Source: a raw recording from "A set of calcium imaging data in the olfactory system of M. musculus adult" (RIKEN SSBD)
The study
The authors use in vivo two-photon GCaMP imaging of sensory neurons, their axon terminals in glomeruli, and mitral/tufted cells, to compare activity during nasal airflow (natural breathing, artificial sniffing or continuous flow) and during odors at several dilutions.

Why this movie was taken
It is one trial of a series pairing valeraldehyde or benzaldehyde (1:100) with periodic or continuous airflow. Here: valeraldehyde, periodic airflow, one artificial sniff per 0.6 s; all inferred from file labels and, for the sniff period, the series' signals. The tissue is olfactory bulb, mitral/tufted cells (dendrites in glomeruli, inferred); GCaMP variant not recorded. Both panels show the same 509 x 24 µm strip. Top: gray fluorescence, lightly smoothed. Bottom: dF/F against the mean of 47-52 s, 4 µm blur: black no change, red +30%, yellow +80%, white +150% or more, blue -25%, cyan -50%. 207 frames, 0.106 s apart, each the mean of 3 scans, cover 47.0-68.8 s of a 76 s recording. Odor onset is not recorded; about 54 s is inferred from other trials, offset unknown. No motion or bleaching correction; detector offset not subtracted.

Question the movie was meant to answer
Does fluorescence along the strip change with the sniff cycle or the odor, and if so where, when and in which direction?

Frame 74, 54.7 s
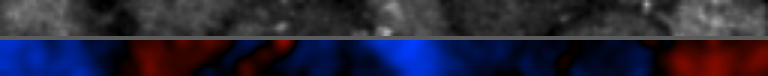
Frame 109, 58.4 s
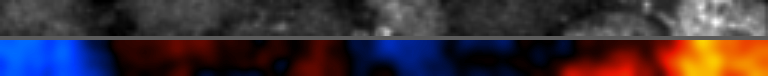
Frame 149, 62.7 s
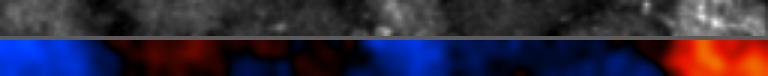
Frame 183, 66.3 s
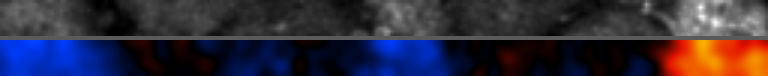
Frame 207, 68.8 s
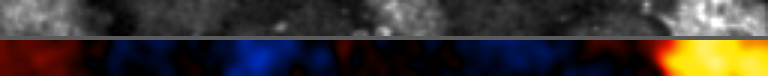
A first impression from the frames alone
A silent gap of at least one sniff separates the odor pulses from the after-response. Seen: pulses continue to 60.4 s, then the patch stays near or below its mean from about 60.8 to 61.4 s, reaching about -18%, while the left end and middle patches still rise at 61.1 s. The kymograph shows the gap along the whole sampled line. Inference: smooth decay of odor or receptor current would not leave the glomerulus less responsive than before odor and then strongly responsive a sniff later. Offset inhibition, brief receptor or terminal refractoriness, or a clean-air purge followed by odor re-entry could. The earlier notes report that the gap recurs in the repeat and with continuous airflow.

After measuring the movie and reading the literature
One near-silent sniff before a glomerulus's after-response
In five of six recordings from one field of a mouse's olfactory bulb, one smell-processing glomerulus went nearly quiet for about one sniff after a pulsed odor ended and then became active again, but the quiet mostly looks like an ordinary fading of the odor response, and the cause of the return is unknown.

The test that a special refractory state would need came out mostly against it. When the fading tail of the last odor pulse is added to the ordinary sniff response, the prediction matches the weak response of the right-end glomerulus in three of four periodic movies; only the valeraldehyde repeat shows a clear extra deficit (0.13 seen, 0.31-0.41 predicted). The decisive test of the return, an odor trace at the nose, cannot be run.

The sequence itself is real. In the main movie the glomerulus peaks for the last time at 60.3 s, is low in frames 131-137, and fires again from 61.5 s. All its columns take part. The drop below ordinary pre-odor troughs is slight (-0.30 against -0.23), and the clean-air sniff still gives a small rise. The rounded neighbor misses the same sniff but has no after-response with valeraldehyde, so the full sequence belongs to one glomerulus.

Gap then after-response appears in five of six movies, the low period ending 6.56-6.77 s after odor onset. With continuous flow the signal climbs smoothly, so the return does not need a sniff. The sixth movie, benzaldehyde with continuous flow, has a long undershoot and no clear return.

The undershoot is not private to this glomerulus. With valeraldehyde the left and middle glomeruli are also below their sniff waveform, although they still follow the sniff. After benzaldehyde both lose it, including the middle one, which that odor drove only weakly.

I conclude that the gap is mainly odor ending: a fading response over one clean sniff, with a small shared undershoot of unknown cause. The later activity is a separate, delayed event. Residual or returning odor is a serious possibility, because this glomerulus is first or joint-first to respond in five of six movies and shows a weak signal a second before the pulses in one. An intrinsic after-response is not excluded; activity in the main movie exceeds the late odor pulses.

Averaging of three scans cannot create a gap lasting seven frames, and neither clipping nor motion explains it. The excerpt stops at 68.8 s, so the end of the after-response is not seen. The mean of 47-52 s as baseline does not create the sequence.

Post-odor suppression and OFF activity in mouse glomeruli are published (PMC13066794). Only the one-sniff timing in one glomerulus, probably from one mouse, was not found in print; the source paper could not be read and may plot it.

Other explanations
1. Glomerulus-specific offset inhibition or refractoriness: about 12%. For: extra deficit in Val40; left and middle follow that sniff there. Against: not needed in 3 of 4 periodic movies; left and middle share the undershoot with valeraldehyde. In Bz35 and Bz36 the left end (rise 0) and middle (0.04, 0.08) also lose the sniff, although a tail plus sniff predicts more, and the middle was only weakly odor-driven there, so depression is not confined to R or to strongly driven glomeruli.
2. Clean-air purge that itself causes the gap, followed by true odor re-entry: about 15%; it overlaps with the best explanation and differs in requiring odor to return. For: fixed timing, R's sensitivity. Benzaldehyde fits if affinities differ: two regions never pause and the rounded region returns one sniff before R. Against: Bz33 shows no clear return in R. Not testable without an odor trace.
3. Brief airflow pause: about 5%. For: with continuous flow all regions dip together near 61 s; left rises slightly less on that sniff in Val39 (0.45 against 0.52). Against: full-size left and middle responses in Val40.
4. Depolarization silencing of receptor neurons: about 2%. Known mainly when OMP is lost (PMC7198493). Against: R answers every odor pulse.
5. Motion, splicing, clipping or averaging: about 1%. No R pixels at the display floor in frames checked, including the gap; shifts at most 0.2 pixel; saturated pixels at most 1% of a frame, no repeated frames.

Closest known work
Nearest: PMC13066794 (opened, passages read): mitral/tufted dendrite imaging in mouse glomeruli; OFF responses anticorrelated with ON responses, lasting long after odor; mentions suppression after odor offset; odor timing verified by photoionization. Same: suppression and after-activity at glomerulus level. Different: in the passages read, no one-sniff gap followed by re-excitation of the same glomerulus. What is left as new is only that timing pattern, in one field.
PMC3578271 (opened, passages read): juxtaglomerular cells with OFF responses that track odor duration; different cells.
PMC7198493 (opened, passages read): receptor-neuron silencing; mechanism only.
PMC4585128 (not opened, listing only): habituation after 30 s of odor.
Patterson et al. 2013, odor afterimage: seen only in a reference list, not opened.

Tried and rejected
- My earlier reading, a depression specific to R, was tested by adding the odor tail to the sniff waveform and mostly failed.
- 'Depression only in strongly odor-driven glomeruli': rejected; the middle loses the sniff after benzaldehyde.
- Deep drop below baseline: weakened.
- A common gap for both right-side glomeruli with valeraldehyde: rejected; the neighbor has no after-response.
- Motion, repeated frames, saturation, floor clipping: rejected.
- Simple dilution as source of the return: questioned; the after-response reaches 1.79 against 1.40 for the last odor pulse in the main movie.
- Cannot be run here: odor and flow traces, sensory-terminal imaging, receptor block, other mice. Last search refused.

